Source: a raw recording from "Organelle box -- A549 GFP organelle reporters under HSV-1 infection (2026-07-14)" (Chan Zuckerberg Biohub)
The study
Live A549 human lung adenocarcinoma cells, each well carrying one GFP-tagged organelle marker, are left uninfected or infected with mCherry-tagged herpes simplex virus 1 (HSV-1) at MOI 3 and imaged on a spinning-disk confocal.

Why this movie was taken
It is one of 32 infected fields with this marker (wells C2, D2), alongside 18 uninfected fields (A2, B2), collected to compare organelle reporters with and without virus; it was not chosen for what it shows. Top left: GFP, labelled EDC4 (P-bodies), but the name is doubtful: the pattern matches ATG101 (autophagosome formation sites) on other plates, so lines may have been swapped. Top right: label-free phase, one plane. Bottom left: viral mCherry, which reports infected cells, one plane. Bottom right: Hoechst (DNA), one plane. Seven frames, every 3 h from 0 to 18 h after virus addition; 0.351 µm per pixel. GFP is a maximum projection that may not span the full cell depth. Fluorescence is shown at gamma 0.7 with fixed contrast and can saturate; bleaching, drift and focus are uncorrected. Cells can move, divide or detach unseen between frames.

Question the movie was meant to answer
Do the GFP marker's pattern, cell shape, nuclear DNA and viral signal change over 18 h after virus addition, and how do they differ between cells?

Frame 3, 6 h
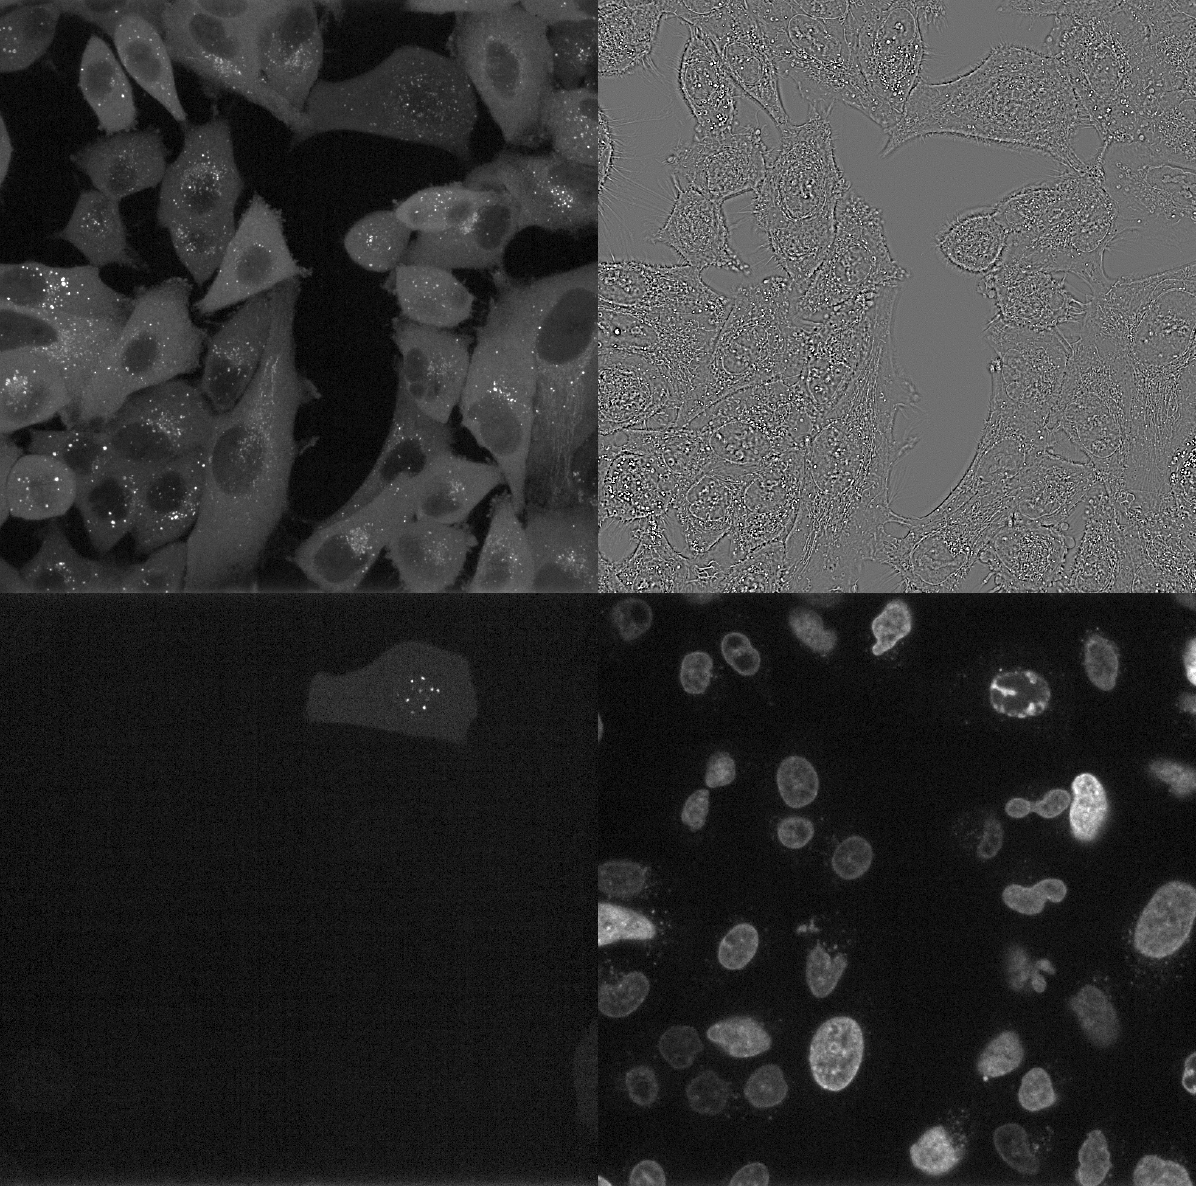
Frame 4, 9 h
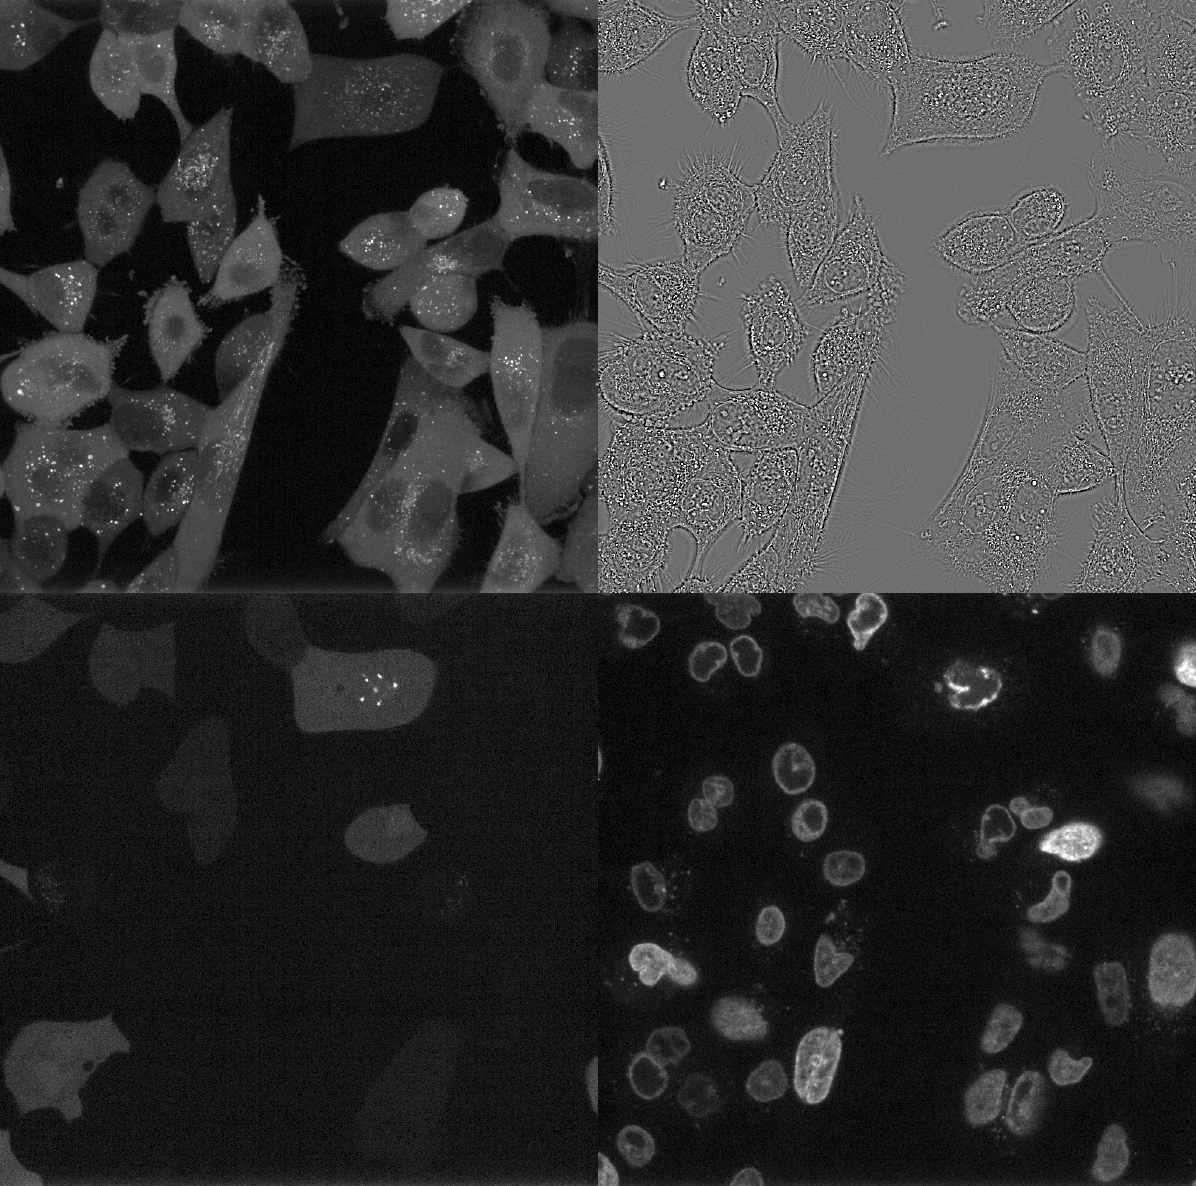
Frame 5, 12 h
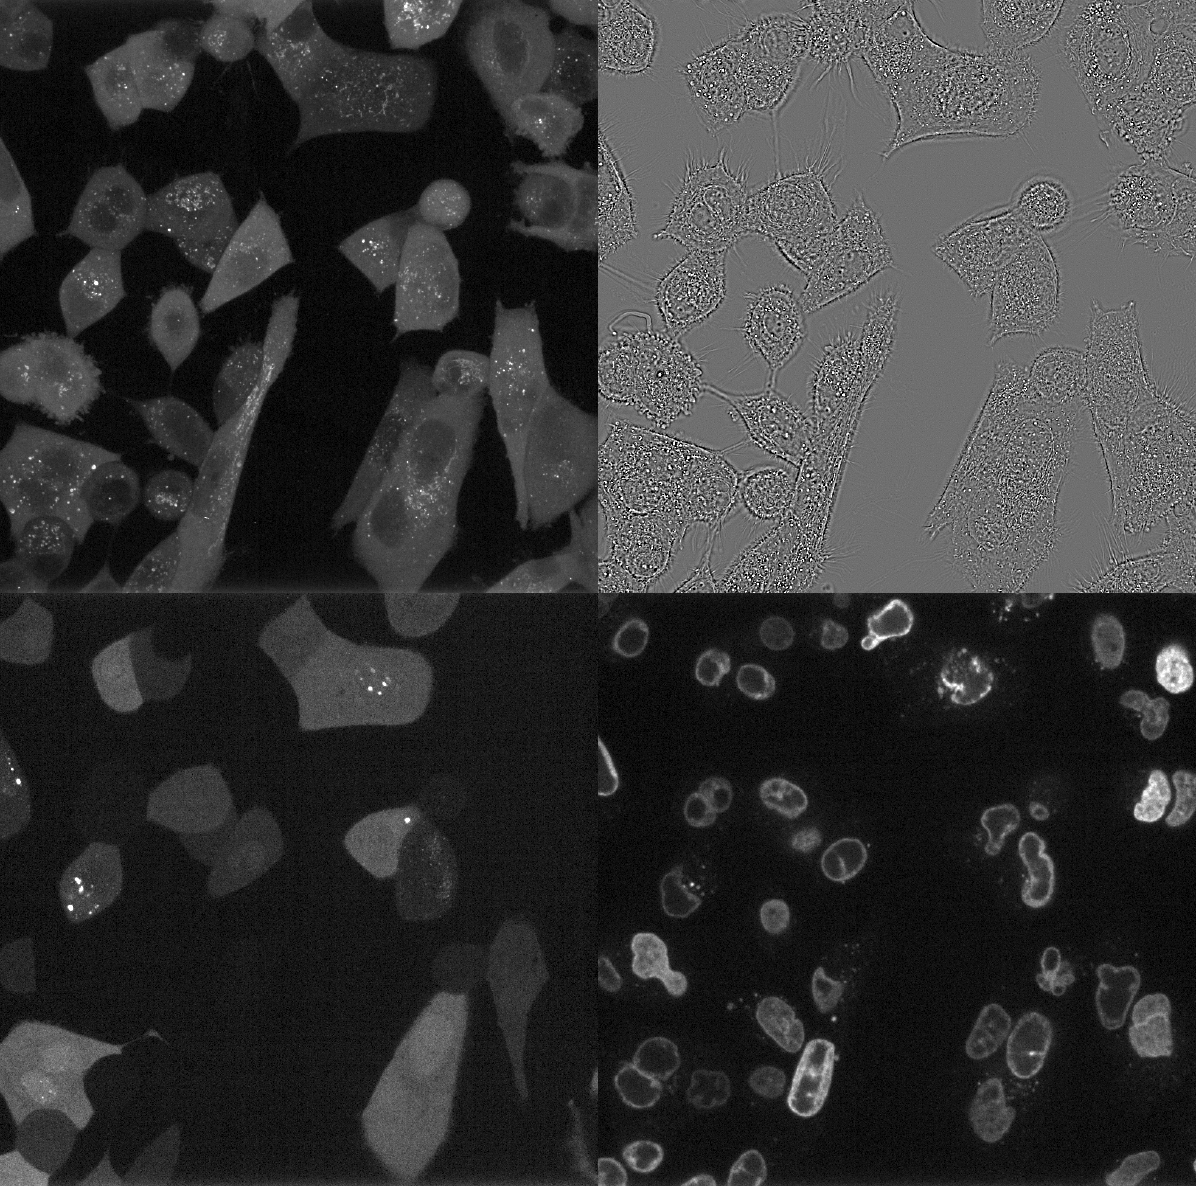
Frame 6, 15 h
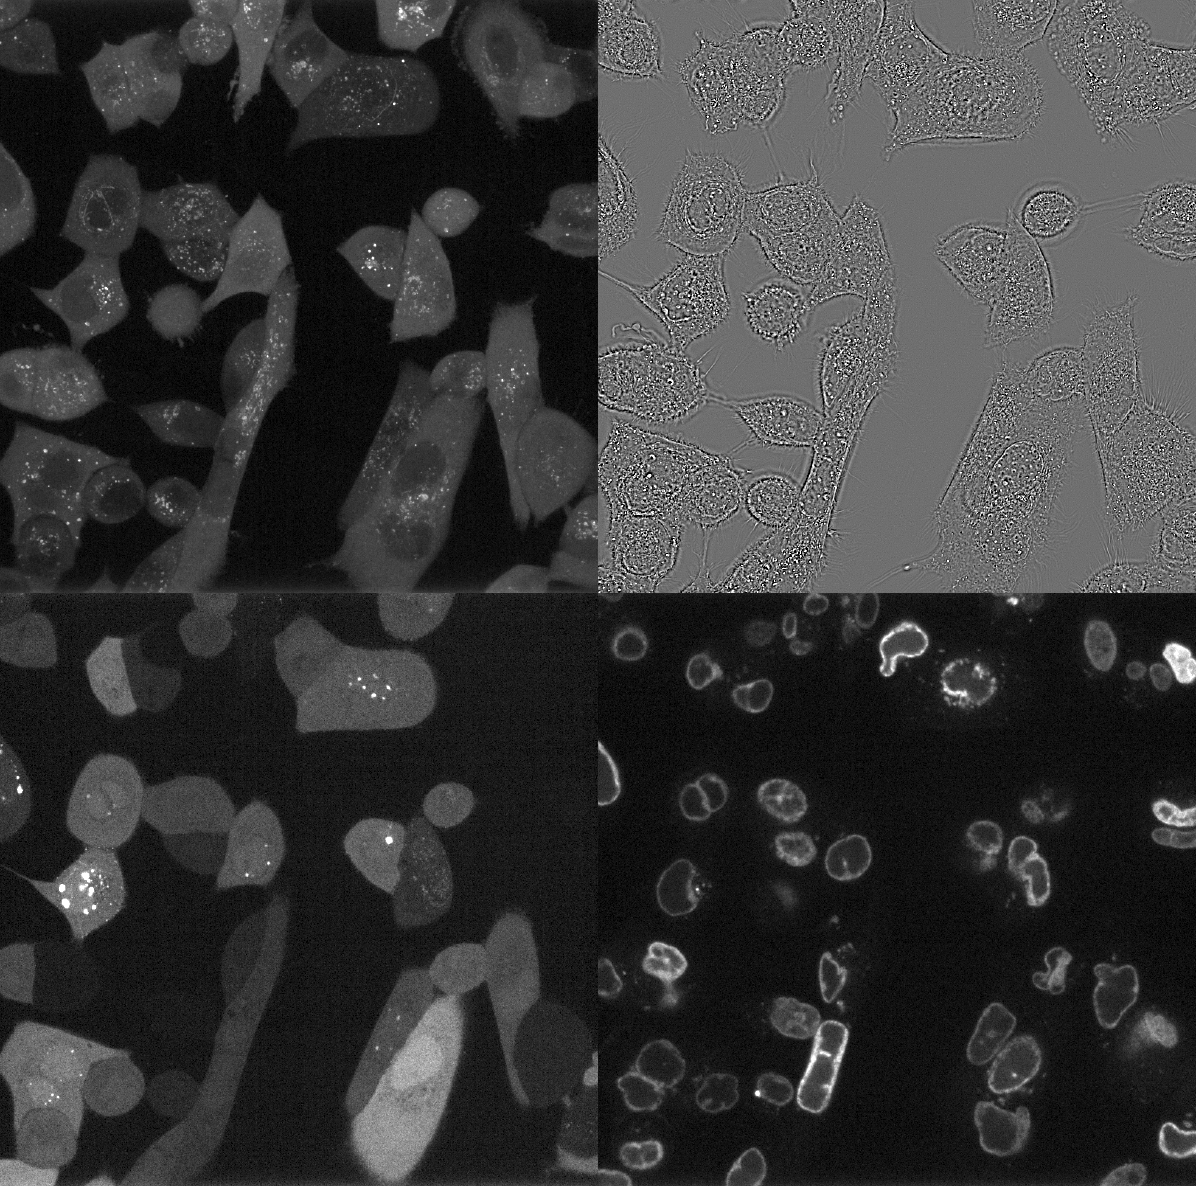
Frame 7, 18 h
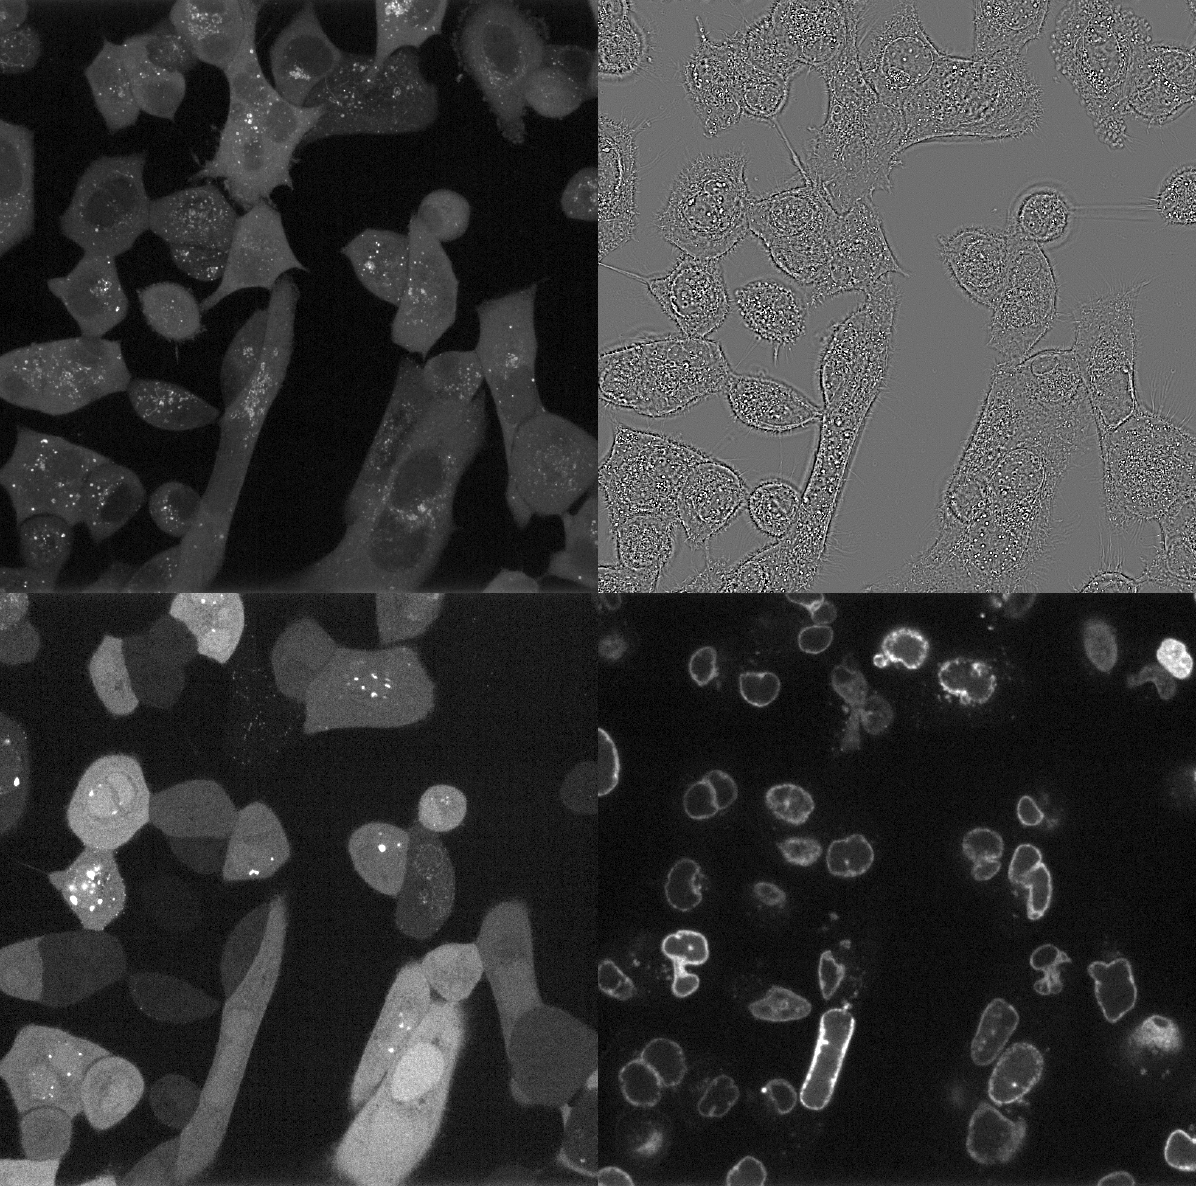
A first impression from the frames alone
GFP marker forms curved strands and loops beside nuclei in some infected cells and remodels them within hours. Seen (notes): a branched strand of about 12 µm beside the first cell's nucleus at 12 h becomes a smooth arc of nearly 20 µm at 15 h, then a curved strand plus a small ring at 18 h. Lines along the upper central-left nuclei appear at 15 h and are mostly gone at 18 h. By eye, two other infected fields show similar loops and three uninfected fields do not. Known: P-bodies are usually compact granules, while HSV-1 can induce autophagy from the nuclear envelope. Inference: an autophagy-initiation protein may be recruited along nuclear or perinuclear membrane late in infection, which would fit ATG101 better than EDC4. The strands could also be protein filaments or folds in thickened cells.

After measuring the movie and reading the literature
Marker dots become strands in virus-treated wells
In lung cells from herpes-treated wells, a green-tagged protein normally seen as dots sometimes lights up long curved strands, loops or tangles near the nucleus: 6 of 66 late crops scored without labels, against 0 of 54 from untreated wells, in too few fields to be sure the virus is the cause.

What is missing comes first. The tag is unconfirmed, no membrane or cytoskeleton marker was imaged, there are no z-stacks in these movies, and rounded uninfected cells are too few to serve as a control. So cause and nature of the strands are untested.

In uninfected cells this GFP marker is a scatter of dots around the nucleus. In the four infected fields examined, some cells instead show arcs, loops, small rings or dense tangles beside the nucleus. In shuffled crops scored without labels, clear strands were in 6 of 66 late infected crops, 0 of 24 early ones and 0 of 54 uninfected ones. Four of the six came from one field and none from the main movie. Blinding was imperfect, and with four infected and two uninfected fields the link to infection is likely, not proven.

Of the four main-movie cells named, two hold: the first positive cell (12-18 h) and the binucleate cell (15 h). The other two look mostly like dots in a row.

Nine of 12 traced strands keep more contrast along their length than 99% of control paths between dots, but only two exceed the single highest control path, and all were chosen by eye. Two automatic detectors showed no clear infected excess and were not validated.

By eye, strands were gone in the next frame in 9 of 12 cells and persisted, changed, in three. Mostly they appeared within one frame of the rise in viral mCherry (9 of 12 datable cells), but three did not, four were still mCherry-dark, and strand-free cells were not compared. Timing is therefore a lead only.

The GFP is a maximum projection of limited depth. It cannot easily draw a bright 10-20 µm curve from nothing, but it can join dots from different depths, show a folded sheet as a line, make loops appear closed, place strands over a nucleus they do not touch, and make a strand vanish by moving out of range. Hoechst is one plane, so rim distances are approximate: 4 of 11 traces followed the rim, 7 did not.

Tubules of Golgi, recycling endosome, ER or nuclear envelope, or a filament-bound protein, all remain possible. The nearest paper opened describes HSV-1 nuclear-envelope-derived autophagy with LC3 (PMC9655901). I found no report of ATG101 or EDC4 on such strands, though ten searches are not exhaustive.

Deciding tests: confirm the tag, score all 50 fields blind, and image z-stacks every few minutes with lamin, Golgi, transferrin-receptor, mitochondrial and tubulin markers.

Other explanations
Golgi or recycling-endosome tubules (0.30). For: juxtanuclear tangle; ATG9A and ATG16L1 occur on recycling-endosome tubules; HSV-1 uses these membranes. Against: no marker.
Cytoskeleton-bound or polymerised tagged protein (0.22). For: smooth arcs; microtubules lose their radial pattern in HSV-1 infection. Against: rings and branches.
Nuclear-envelope recruitment or nuclear-envelope-derived autophagy (0.20). For: 4 of 11 traces follow the rim; such autophagy is reported from about 8 h. Against: 7 of 11 do not; tangle and part of the D_2_6 strand lie away from the rim.
Elongated mitochondria or ER (0.15). For: mitochondria elongate and branch in HSV-1 infection. Against: one or a few strands in most cells.
Folds or edges of thick, rounded cytoplasm (0.08). For: infected cells are rounder and rounded uninfected cells are too few for a control. Against: lines inside cells, well above local cytoplasm.
Chance rows of puncta (0.03 for the clear cases). For: one control path reached 0.43. Against: 9 of 12 traces exceed every control frame's 99th percentile.
Bleed-through (0.02). Against: most bright Hoechst rims lack a GFP line; some strand cells are mCherry-dark.

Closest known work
Nearest: PMC9655901 (opened, passages read), review of HSV-1 and autophagy. Same: HSV-1-induced structures from nuclear membrane, about 8 h. Differs: rolled four-layered membranes with LC3, Beclin-1-independent; the passages show no ATG101 or EDC4 strands. It also says viral Us3 inactivates the ULK1 complex. Left as new: this GFP marker on micrometre-long strands, loops and tangles in living cells from infected wells.
PMC9262197 (opened, passages): HSV-1 in U2OS and fibroblasts; Golgi tubular early then fragmented, mitochondria elongated, microtubules compact. Differs: the passages show no autophagy-initiation or P-body marker; fixed or frozen cells.
PMC8262985 (opened, passages): long recycling-endosome tubules in HSV-1-infected cells, but on CHMP4C depletion.
PMC5891424 (opened, passages): ATG9A on SNX18-induced tubules; overexpression, no virus.
PMC9931213, PMC11062386 (abstracts only): ATG13:ATG101 binds ATG9A.
PMC13544240 (abstract only): ATG13:ATG101 inserts in membranes.
PMC9987799 (abstract only): EDC4 in P-bodies.

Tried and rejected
Multi-orientation ridge filter: joined puncta into networks, counts often higher in uninfected fields. Linear-opening filter: no clear separation of infected from uninfected. Neither was validated on a visible strand. A first run printed nothing.
'Strands follow the nuclear rim': combined p=0.001, but carried by 3-4 of 11 traces, all in well C2, several from the same cells, so not independent.
'Strands mark onset of viral signal': 9 of 12 datable cells within one frame, 3 outside, 6 not datable. Because mCherry rises in many cells between 9 and 15 h, this may be coincidence; I withdraw it as a finding.
In my first version I said three traces overlap the control maxima; against the largest control path, 10 of 12 do.
The last literature search was refused, limit reached.

